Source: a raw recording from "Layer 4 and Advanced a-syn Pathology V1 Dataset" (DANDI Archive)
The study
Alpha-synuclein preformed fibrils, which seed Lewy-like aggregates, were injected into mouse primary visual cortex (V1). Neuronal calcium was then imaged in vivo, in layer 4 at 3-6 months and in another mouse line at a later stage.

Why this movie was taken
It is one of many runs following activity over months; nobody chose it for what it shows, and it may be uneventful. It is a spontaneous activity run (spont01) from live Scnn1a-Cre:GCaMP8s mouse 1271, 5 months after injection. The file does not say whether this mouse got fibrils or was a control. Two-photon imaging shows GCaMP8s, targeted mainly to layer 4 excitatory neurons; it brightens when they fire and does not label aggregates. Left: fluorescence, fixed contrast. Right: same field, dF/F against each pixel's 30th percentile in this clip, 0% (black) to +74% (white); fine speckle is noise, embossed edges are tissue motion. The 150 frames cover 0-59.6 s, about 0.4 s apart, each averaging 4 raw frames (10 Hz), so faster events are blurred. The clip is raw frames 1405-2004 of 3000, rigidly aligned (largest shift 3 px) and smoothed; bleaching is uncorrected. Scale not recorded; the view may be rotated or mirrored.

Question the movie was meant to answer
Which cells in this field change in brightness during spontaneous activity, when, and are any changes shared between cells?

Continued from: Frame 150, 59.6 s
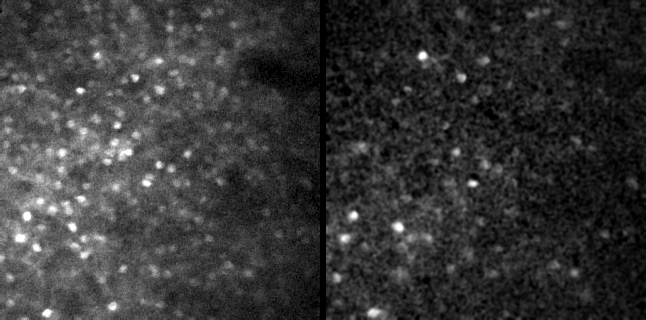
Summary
Layer 4 excitatory neurons receive visual thalamic input and excite one another, under the control of unlabelled inhibitory cells. Firing admits calcium, which GCaMP8s reports. Throughout the minute, small and changing sets of neurons were active, on average three to five of about 70 responsive cells at once, and several returned repeatedly. A loose group fired in overlapping bursts at 6.4-8.4 s, followed by a lull at 10.8-12.0 s. An edge and a central neuron were bright together at 15.2-16.0 and 18.8-19.2 s, then partly separated; the edge one fired again alone at 38.4 s. The tightest shared event came at 24.8-25.2 s, when eight distant neurons started within two frames and about ten were active together, before they diverged. One neuron above the dense cluster stayed high for long stretches, notably from 24.8 s to 37.2 s and from 40.8 to 48.0 s, probably through repeated firing. New or returning cells burst at 50.4, 53.2, 55.2 and 58.4-59.6 s. The haze repeatedly rose and fell by 10-30%, and most resting somata followed it, so field-wide change says little about which cells fire.

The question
The movie answers much of this. It shows clearly which neurons change, and when: the isolated cell at 0.0 s, the edge-central pair at 18.8 s, the neuron above the dense cluster and the lower-field neuron at 28.4 s, the edge neuron again at 38.8 s, and several separate cells at 59.6 s. Most overlap is loose. The largest number of cells active at once, ten, is within what chance alignment of these bursts can give. The onsets at 24.8-25.2 s are tighter than about 98-99% of random time shifts, and 17 of 2,346 cell pairs are as strongly correlated as the edge-central pair, where about five are expected. So some sharing probably exceeds chance, although tissue movement may add to it and its source, thalamic, recurrent or arousal, is not visible. No population-wide burst occurs. Nothing here can be attributed to alpha-synuclein, because treatment is unknown.

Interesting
First, the neuron above the dense cluster has repeated high-calcium episodes lasting seconds. This could mean strong recurrent drive, raised excitability or altered calcium handling. I am confident of the episodes, but not the cause. Tracking it across months, with targeted recordings and known treatment groups, would test this.

Second, the 24.8-25.2 s event and the edge-central pair suggest brief shared input whose influence varies. The pair's correlation over the minute is 0.66, above every time shift tried, but it was picked from many pairs and the edge cell later fires without its partner. Confidence is moderate for the event and low for the pair. Correlations across all 3000 frames, with neuropil subtracted, would test it.

Third, the haze often builds over seconds and falls within about a second, as at 22.0-22.8 and 30.4-31.2 s. In large falls more than 90% of resting somata dim with it, which focal movement alone would not produce, though dark somata at 5.6 s and embossed ones at 22.0 and 52.4 s show that the tissue does move. Swings of similar size occur in two other recordings of this animal and in one of another mouse. Shared activity in axons and dendrites is a likely contributor; in layer 2/3 of V1, neuropil signals are coherent over at least 200 µm [PMC5519560]. Changes in blood absorption or total light remain possible. I am confident of the pattern, less of its source. A calcium-insensitive reference label with pupil and locomotion recording would separate these.

